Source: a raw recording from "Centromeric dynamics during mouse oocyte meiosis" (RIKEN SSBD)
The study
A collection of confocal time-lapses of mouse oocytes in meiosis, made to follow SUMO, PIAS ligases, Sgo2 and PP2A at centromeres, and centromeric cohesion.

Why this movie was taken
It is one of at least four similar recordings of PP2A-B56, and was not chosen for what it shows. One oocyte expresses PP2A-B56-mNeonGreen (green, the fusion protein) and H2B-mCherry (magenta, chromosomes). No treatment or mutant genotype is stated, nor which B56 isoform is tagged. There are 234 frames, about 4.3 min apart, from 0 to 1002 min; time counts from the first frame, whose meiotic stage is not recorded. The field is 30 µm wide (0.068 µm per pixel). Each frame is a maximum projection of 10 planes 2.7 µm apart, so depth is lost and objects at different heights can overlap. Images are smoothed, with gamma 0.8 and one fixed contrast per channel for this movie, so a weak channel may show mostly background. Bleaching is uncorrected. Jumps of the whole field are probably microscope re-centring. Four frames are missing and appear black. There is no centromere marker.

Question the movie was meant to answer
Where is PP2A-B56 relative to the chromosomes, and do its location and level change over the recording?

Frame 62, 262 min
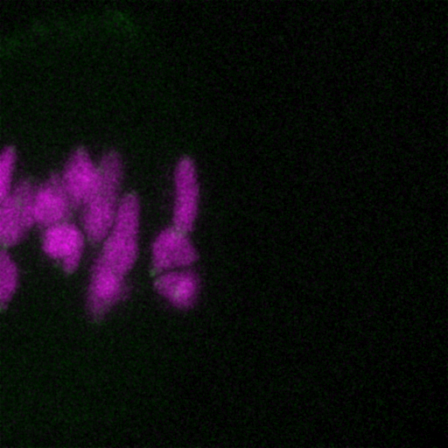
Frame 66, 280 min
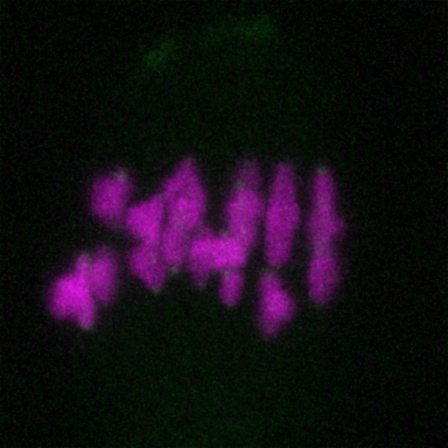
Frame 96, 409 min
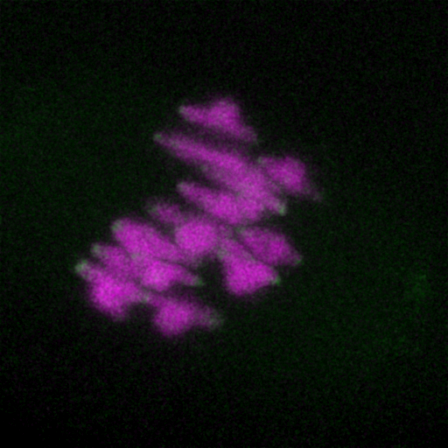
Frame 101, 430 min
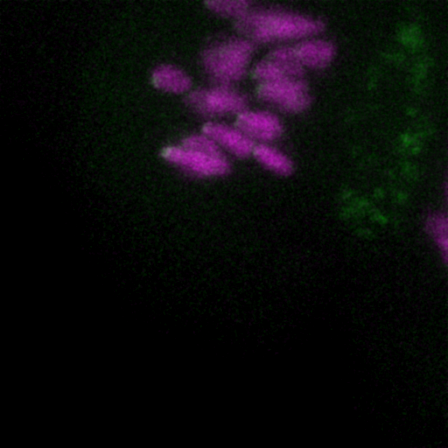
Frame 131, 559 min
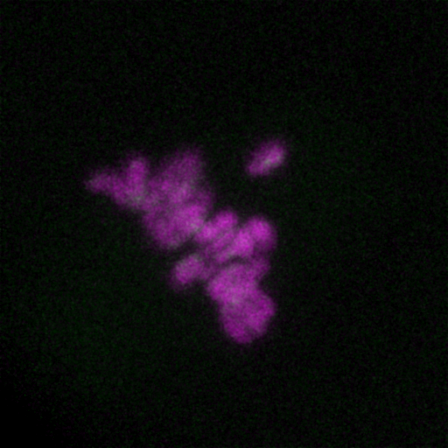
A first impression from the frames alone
PP2A-B56 appears as discrete midzone granules within one frame of anaphase and compacts into a very bright midbody-like body. Seen: no granules lie between the sets at 426 min. A band of separate granules is there at 430 min, dozens of foci at 439 min, and one intense body about 8 µm long at 452–507 min, far brighter than any chromosomal signal. Known: in mitotic cells KIF4A brings PP2A-B56 to the central spindle, but the background discusses this phosphatase only at centromeres. Inference: Cdk1 loss at anaphase may license rapid binding to midzone microtubule bundles, giving PP2A-B56 a role in polar body cytokinesis. The notes report the same enrichment in three sibling recordings, so it recurs. Overexpression could exaggerate it.

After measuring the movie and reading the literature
Tagged phosphatase floods the oocyte's division bridge
In four of four recorded mouse oocytes, a tagged phosphatase known mainly from centromeres appears within minutes of anaphase as dozens of granules between the separating chromosomes, and then as one very bright body that is probably the bridge to the polar body; the natural, untagged protein was not tested.

The deciding tests cannot be run on these movies: there is no tag-only control, no microtubule marker and no endogenous stain. What follows concerns one tagged fusion in four oocytes.

Until anaphase I, PP2A-B56-mNeonGreen is faint, with small spots at the tips of stretched bivalents. At 426 min the homologs part and the space between them looks empty. One frame later it holds about 26 granules, and by 439 min about 40, centred 0.53 of the way between sets 22 um apart. After a re-centring jump, a single clipped body about 8 um long lies to one side of the chromosomes, at least 8 times brighter than chromosomal green. It is seen until 507 min, then leaves the field.

The three siblings repeat this, so 4 of 4. In the 40 frames before anaphase, green-excess area is at most 8.9 um2, against peaks of 60-89 um2. Faint off-chromosome patches do occur earlier in the main movie but are small. Across 13 two-set frames the green centroid lies 0.36-0.64 of the way between the sets. In L7, and only there, the cell outline shows the body in the neck between a large cell and a small lobe.

Maximum projection may merge granules, alter apparent area and shape, and hide depth, so counts, compaction and hollowness are approximate; it cannot put signal between the sets in four oocytes. Gradual accumulation is clean only in L7. Totals fluctuate during compaction in L14 and L13, and clipping hides the peak, so squeezing and further recruitment cannot be told apart.

Spindle midzone becoming midbody is the best reading, inferred from place and timing. It follows the order of MKLP1-GFP in live mouse oocytes: midzone, midbody, remnant. KIF4A is a reasonable recruiter: it is at this midbody and binds B56 in human cells; RacGAP1 is an equal candidate. Recruiter, Cdk1 trigger and any role in cytokinesis are untested.

The nearest paper I opened reports B56 subunits on the anaphase I central spindle of C. elegans oocytes, and mitotic central-spindle PP2A-B56 is established. What remains new is the mouse oocyte and the bright later body, and even that may be visible in the source's own Fig S2B, which I could not open. The early bowl shape recalls the midbody cap, but its orientation went against that reading. Staining endogenous B56 with MKLP1 at anaphase-telophase I would test the main doubt, overexpression.

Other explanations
1. Overexpression or tag artefact: excess fusion trapped in the dense midbody. For: expressed fusion, no tag-only control. Against: centromeric spots show the fusion can localise plausibly; the midzone plate is already selective before a dense midbody exists. About 25% that the level is mostly exaggerated; about 10% that the location itself is false. Untestable here.
2. Aggregates, vesicles or autofluorescent material swept between the sets. For: faint off-chromosome patches exist earlier in main. Against: those are far smaller and dimmer; the granules appear suddenly at one place and stage in 4/4. About 4%.
3. Projection, clipping, colour mixing or splicing. Maximum projection of planes 2.7 um apart can merge or hide granules, so counts are approximate; it can change apparent area when the plate tilts, and can make a shell look like a bowl. It could not create bright signal between the sets in 4/4. Clipping hides the true peak. No averaging or splice explains it. About 1% for the whole finding; substantial for shape and compaction details.
4. Condensation of granules only, with no further recruitment: cannot be excluded for the late step, because of clipping and edge losses; the first appearance from nearly nothing is recruitment in L7.
5. A recruiter other than KIF4A (RacGAP1/centralspindlin, a BUB1-type route as in worms): about as likely as KIF4A.

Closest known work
Nearest opened: PMC7787666, C. elegans oocytes: PP2A scaffold PAA-1 and B56 subunits PPTR-1/PPTR-2 concentrate on the anaphase I central spindle through the BUB-1 LxxIxE motif. Same: oocyte meiosis I, PP2A-B56 between segregating homologs. Differs: worm; PAA-1 gone by late anaphase; no bright persistent midbody in the passages read. Left as new: the mouse oocyte, and the later bright body.
PMC12357305 (opened) and PMC7108865 (opened): cite KIF4A-PP2A-B56 at the mitotic central spindle (Bastos 2014; PMC4137060 was tried by recalled id and is not in the collection).
PMC6065292 (opened): Kif4a at the midzone/midbody of mouse oocytes; knockdown lowers polar body extrusion; no passage matched PP2A.
PMC10654508 (opened): mouse oocyte midbody with MKLP1/RACGAP1 cap and persistent remnant; no B56 in the passages read.
PMC7072534 (opened): review of PP2A-B56 in mouse oocyte meiosis I; returned passages concern kinetochores, checkpoint and cohesin.
PMC6398977 (opened): B56 isoforms at centromere and kinetochore; no midzone passage found.
PMC7617652 (opened): SGO2/PP2A at human oocyte centromeres; no midzone passage found.

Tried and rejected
Midbody cap pointing to the polar body: intensity shift away from the tracked set reaches -0.34 um (L13), -0.38 um (L7), -0.19 um (L14), -0.17 um (main), then goes to zero or positive (up to +0.21 um) within a few frames, and does not agree with which cell is tracked. Rejected.
Constant total during compaction: contradicted or unreadable in L14 and L13, clipped in all. Not claimed.
A 9.0 um set separation at main frame 100, which I gave in the first draft: it came from a small fragment, not a full set. Withdrawn.
True peak or decay time: prevented by clipping and re-centring. In L7 the sum drops from 1893 (frame 141) to 285 (144) beside a fragmenting polar body, possibly leaving the focal range; not interpreted.
First on/off-chromosome brightness measure: body pixels leak into the red mask. Discarded for brightness.

